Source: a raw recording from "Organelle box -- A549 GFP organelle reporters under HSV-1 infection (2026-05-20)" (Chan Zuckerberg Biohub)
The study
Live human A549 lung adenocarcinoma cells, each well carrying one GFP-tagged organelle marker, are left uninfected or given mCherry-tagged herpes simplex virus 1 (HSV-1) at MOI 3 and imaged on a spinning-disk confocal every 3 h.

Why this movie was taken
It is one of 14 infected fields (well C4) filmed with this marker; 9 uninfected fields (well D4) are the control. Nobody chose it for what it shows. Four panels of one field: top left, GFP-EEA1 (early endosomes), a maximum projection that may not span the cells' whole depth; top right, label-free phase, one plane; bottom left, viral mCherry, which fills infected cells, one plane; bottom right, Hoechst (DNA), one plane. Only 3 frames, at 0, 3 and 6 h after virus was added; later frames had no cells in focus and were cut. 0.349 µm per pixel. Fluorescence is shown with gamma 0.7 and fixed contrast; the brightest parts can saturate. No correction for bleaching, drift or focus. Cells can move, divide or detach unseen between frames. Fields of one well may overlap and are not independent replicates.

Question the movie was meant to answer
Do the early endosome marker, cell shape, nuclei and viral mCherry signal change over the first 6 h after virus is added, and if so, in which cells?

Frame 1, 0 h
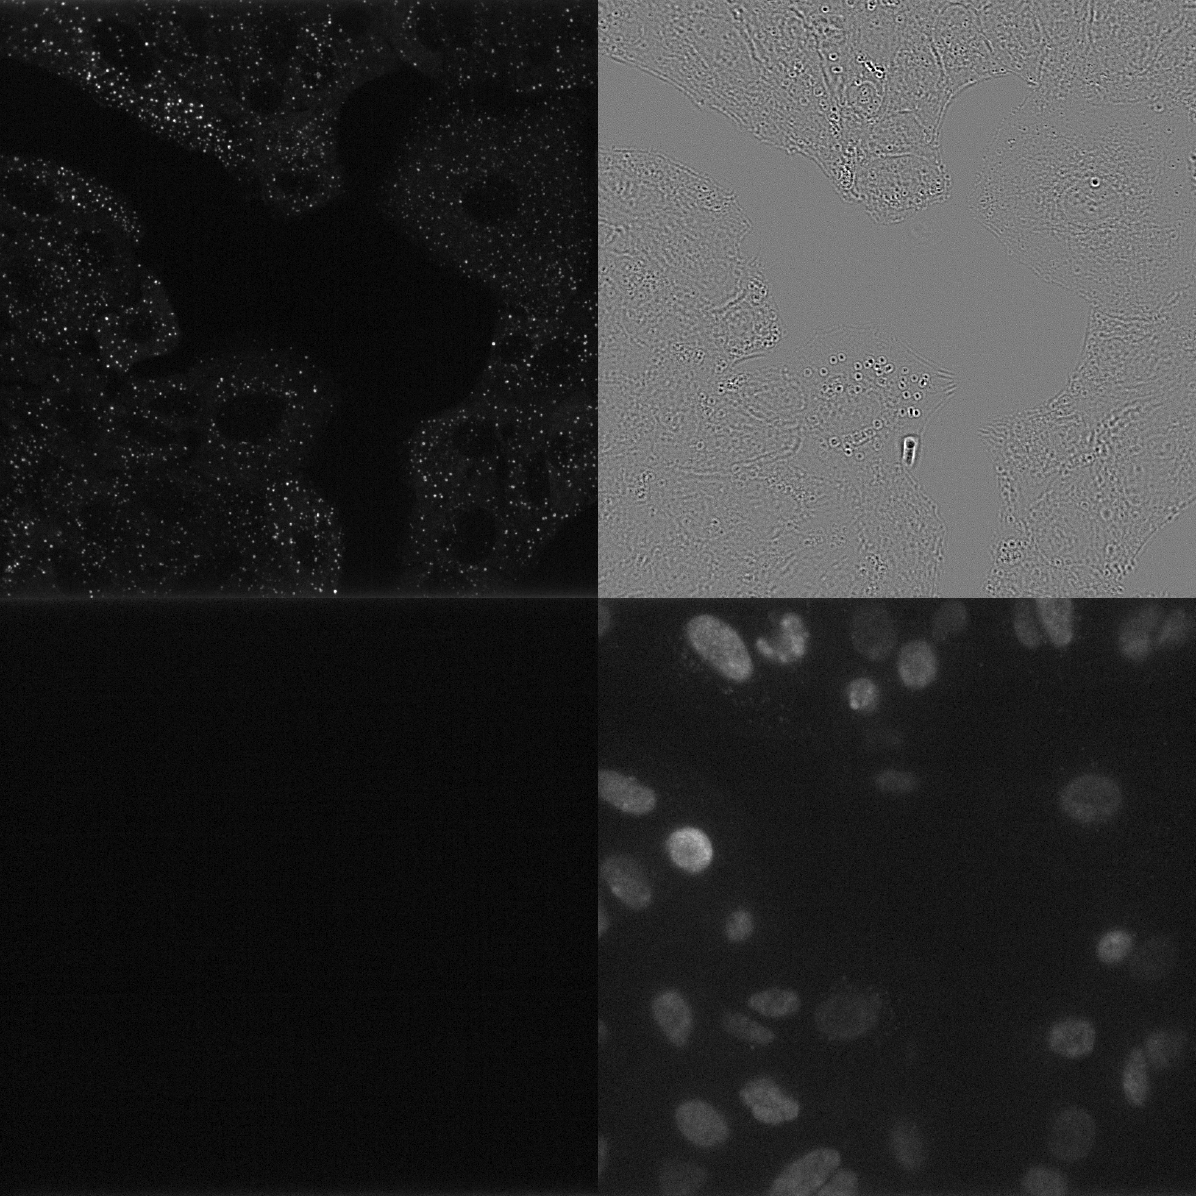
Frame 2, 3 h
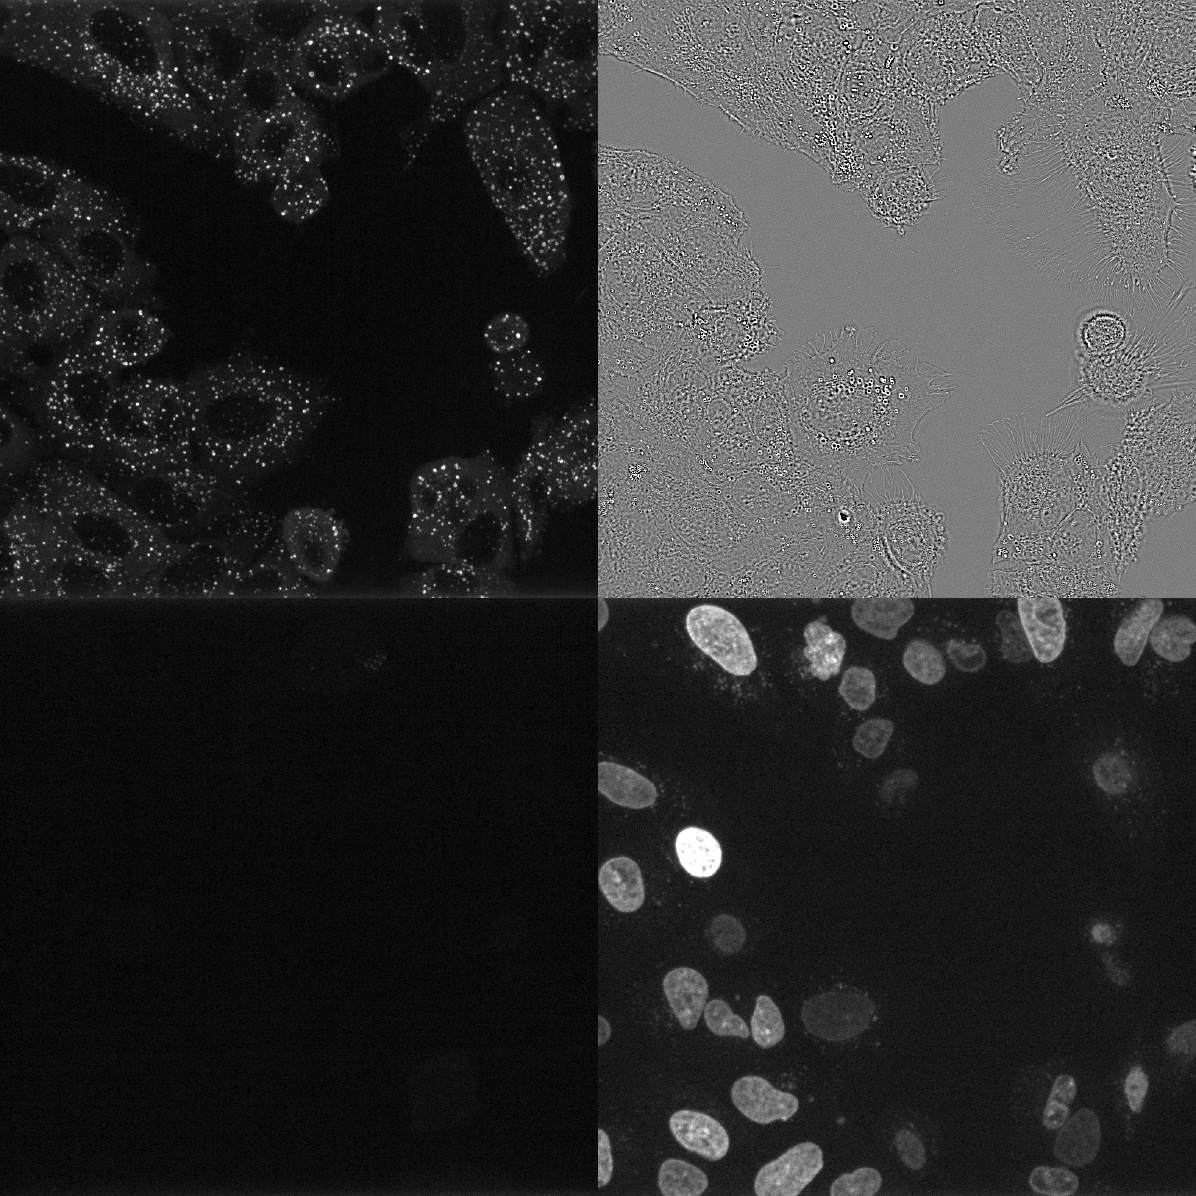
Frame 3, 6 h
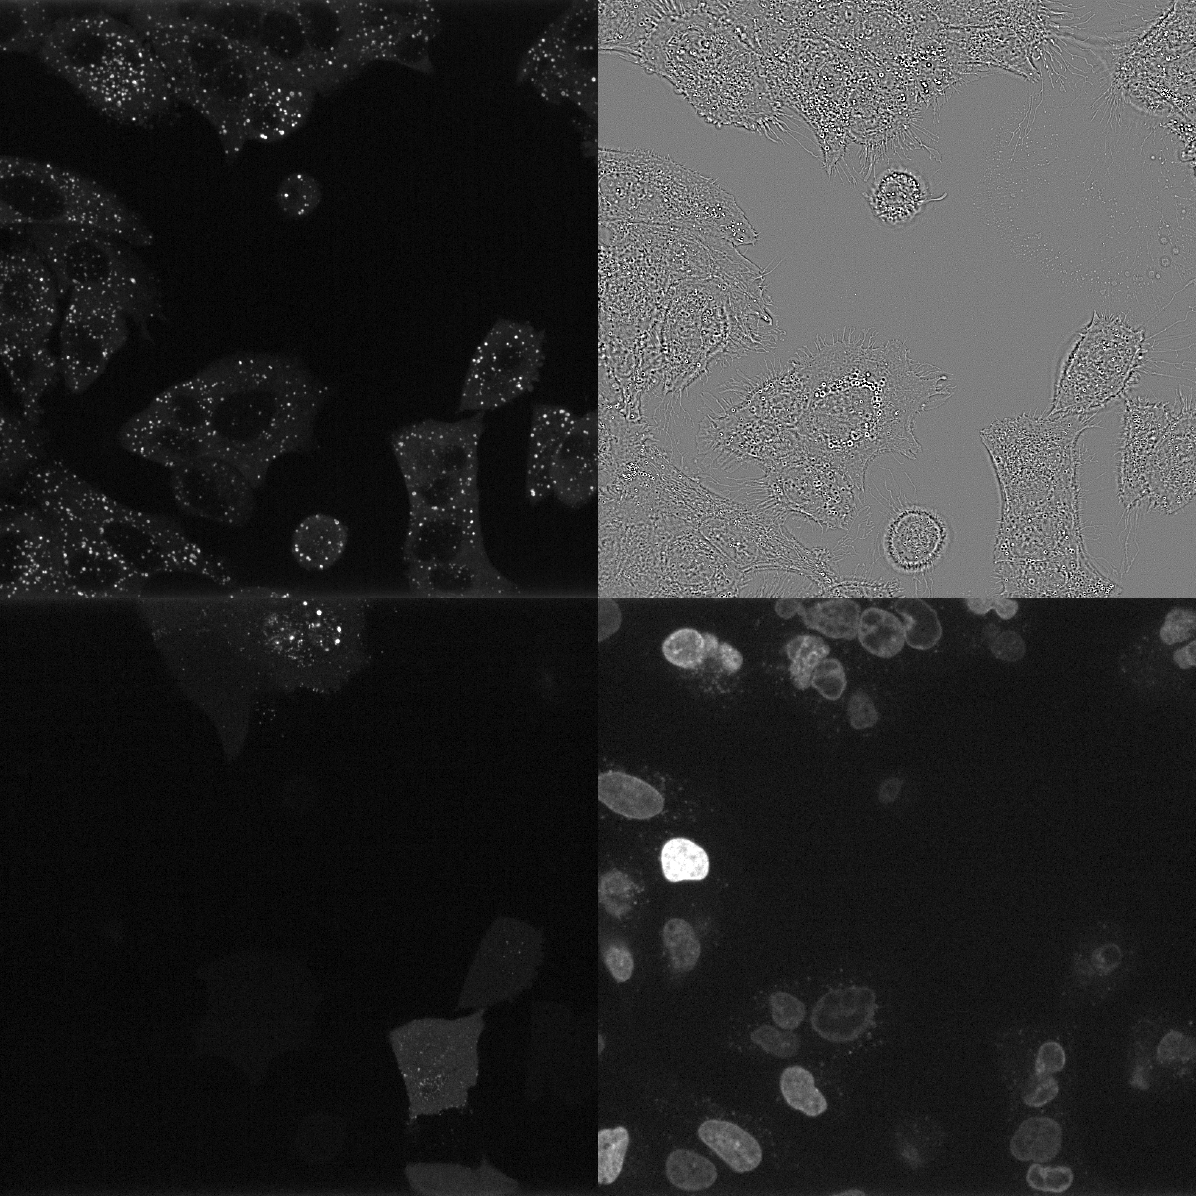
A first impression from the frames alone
MCherry foci over nuclei appear while whole-cell mCherry is still faint, and only some expressing cells have them. The background says viral mCherry fills infected cells, yet at 3 h specks lie over a hollow upper-island nucleus, and at 6 h large bright foci cover two neighbouring nuclei. The lower-right cell, also strongly positive, is mostly diffuse with only small specks. A freely diffusing reporter would not be expected to make such foci. The tag may be on a protein that concentrates in replication or capsid-assembly sites, so the cells may be at different stages, or the foci may be aggregates or autofluorescent bodies above the nucleus. One mCherry plane cannot separate these.

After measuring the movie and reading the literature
Some herpes-infected cells gather viral mCherry into spots
Six hours after herpes virus was added, the virus's red tag had gathered into spots in 7 of 35 red cell regions in one well, often but not only over the nucleus, while other equally red cells stayed even; what the spots are is untested.

What the spots are cannot be told from this movie. The fusion is unnamed, there is one mCherry plane, and the one test of a replication-compartment reading that could be run, exclusion of Hoechst at the foci, failed in 3 of 3 nuclei.

That there are spots in some infected cells is well supported. Counting only spots above six times the noise of their own cell region, 7 of 35 mCherry-positive regions in four infected fields have three or more at 6 h, and 2 of 7 at 3 h. No uninfected frame (0 of 16, two fields) has a comparable cluster. A previous fixed threshold gave 14 of 40, but shot noise in bright cells had inflated it.

Spots can come while the cell is faint. At 3 h the two spotted cells are 3 and 5 units above background, and all 10 of their spots lie over Hoechst; four regions as bright or brighter have none. Number and peak height of the 3 h specks alone do not exceed the worst control frames. Their clustering does: 7 and 5 spots within 12 pixels, against at most 2 in controls. Both cells go on to large foci at 6 h.

By 6 h nuclear preference is weak. In the upper island 19 of the 28 brightest spots are inside the nuclear outlines, but 60 of all 106 are outside. Over all fields 57 of 90 spots lie over Hoechst against 46.5 expected, and in one spot-rich cell only 4 of 17. Single planes cannot put a focus inside a nucleus, and mCherry-Hoechst alignment was not measured.

Brightness does not decide which cells have spots. A region at 30 units has 17, three at 28 to 32 have none, and the two brightest have none. Cells without spots are without them in that plane only.

The leading explanation, at about 45%, is a tag on a viral protein that collects in nuclear bodies and particles. The nearest opened paper, PMC3432071, shows nuclear aggregates in 25% of nuclei at 6 h with a GFP-tagged capsid protein, and a review regards such aggregates as dead ends, not assembly sites. The 28 of 35 regions without foci, including the brightest, and off-nucleus foci speak against it as a full account. Aggregated or acid-held free mCherry (30%) and a mixed stock (15%) remain open.

What is left as new is small: an unnamed mCherry virus in one A549 well is focal in a minority of cells. The practical message is that mCherry in this archive is not always an even cell fill.

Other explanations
1) Aggregates of untargeted mCherry, or mCherry held in acid compartments, lying over or beside the nucleus: 30%. For: foci outside nuclei; red proteins stay fluorescent at low pH. Against: specks occur at diffuse signal 3 to 5 units above background, while cells at 48 and 52 units have none. Untested: no lysosome marker.
2) Mixed virus stock, some genomes making a fusion and others free mCherry: 15%. For: 17 spots against 0 at matched diffuse signal; reversion to non-fluorescent virus and recombination are described for tagged viruses. Against: no genotype; stage or an aggregation threshold would also do. Untested.
3) Incoming or newly released particles: about 6% for large foci; more plausible for small spots on the nearly unlabelled neighbour. Against: foci grow and saturate.
4) Autofluorescence, bleed-through, noise or display: about 4% for the 6 h foci. Against: no clusters in 16 uninfected frames and no EEA1 match. The 3 h specks could individually be autofluorescence; their clustering argues otherwise.

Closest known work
Nearest, PMC3432071 (passages opened): HSV-1 with tagged VP26. Same: nuclear fluorescent aggregates in a subset of cells (25% of nuclei at 6 h with a GFP strain) and nuclear capsids in more than 30% of cells at 4 h with another strain. Differs: known fusions, antibodies and electron microscopy; its mRFP tag aggregates little. Left as new: only that this unnamed mCherry virus in A549 shows foci in 7 of 35 positive regions at 6 h, not predicted by diffuse level.
PMC4664988 (passages opened): review; capsid-protein nuclear aggregates ('assemblons') are dead ends, larger with dimerizing tags; also recombination and low-pH stability of red proteins. Tag here unknown.
PMC5977239 (passages opened): HSV-2 VP26-mNeonGreen; nuclear, cytoplasmic and membrane fluorescence, no aggregates; notes reversion of earlier tagged viruses.
PMC6570482, PMC5671993, PMC10901367 (abstracts only): cell-to-cell variation in HSV-1 expression, including onset spread over more than 3 h; none concerns foci.

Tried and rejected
Could data handling produce it? Projection: no, mCherry is a single plane and not a maximum projection; but a single plane can miss foci elsewhere in depth, so cells without foci are without foci in that plane only, and over-nucleus is not in-nucleus. Averaging: none stated beyond reduction in size, which would blur spots rather than make them. Excerpting: later frames were cut here, but longer movies show the foci again. Gamma and saturation distort peak brightness (46 saturated pixels at 6 h), not presence; the 6 SD test uses each region's own noise.
Rejected: the fixed-threshold fraction 14 of 40 and its strong correlation with diffuse level (rho 0.73), which fell to 7 of 35 and rho 0.36 once noise was allowed for. Nuclear confinement: 60 of 106 spots outside. Foci filling Hoechst-dark zones: not significant in 3 of 3 nuclei. EEA1 association: no excess. A 3 h claim from spot number alone: at control levels. Misalignment: mCherry and GFP fit best at zero shift in the main movie, 0 to 3 px elsewhere with poorer fits; mCherry against Hoechst was not measured, which limits every in-nucleus count. Automatic watershed of touching nuclei failed.

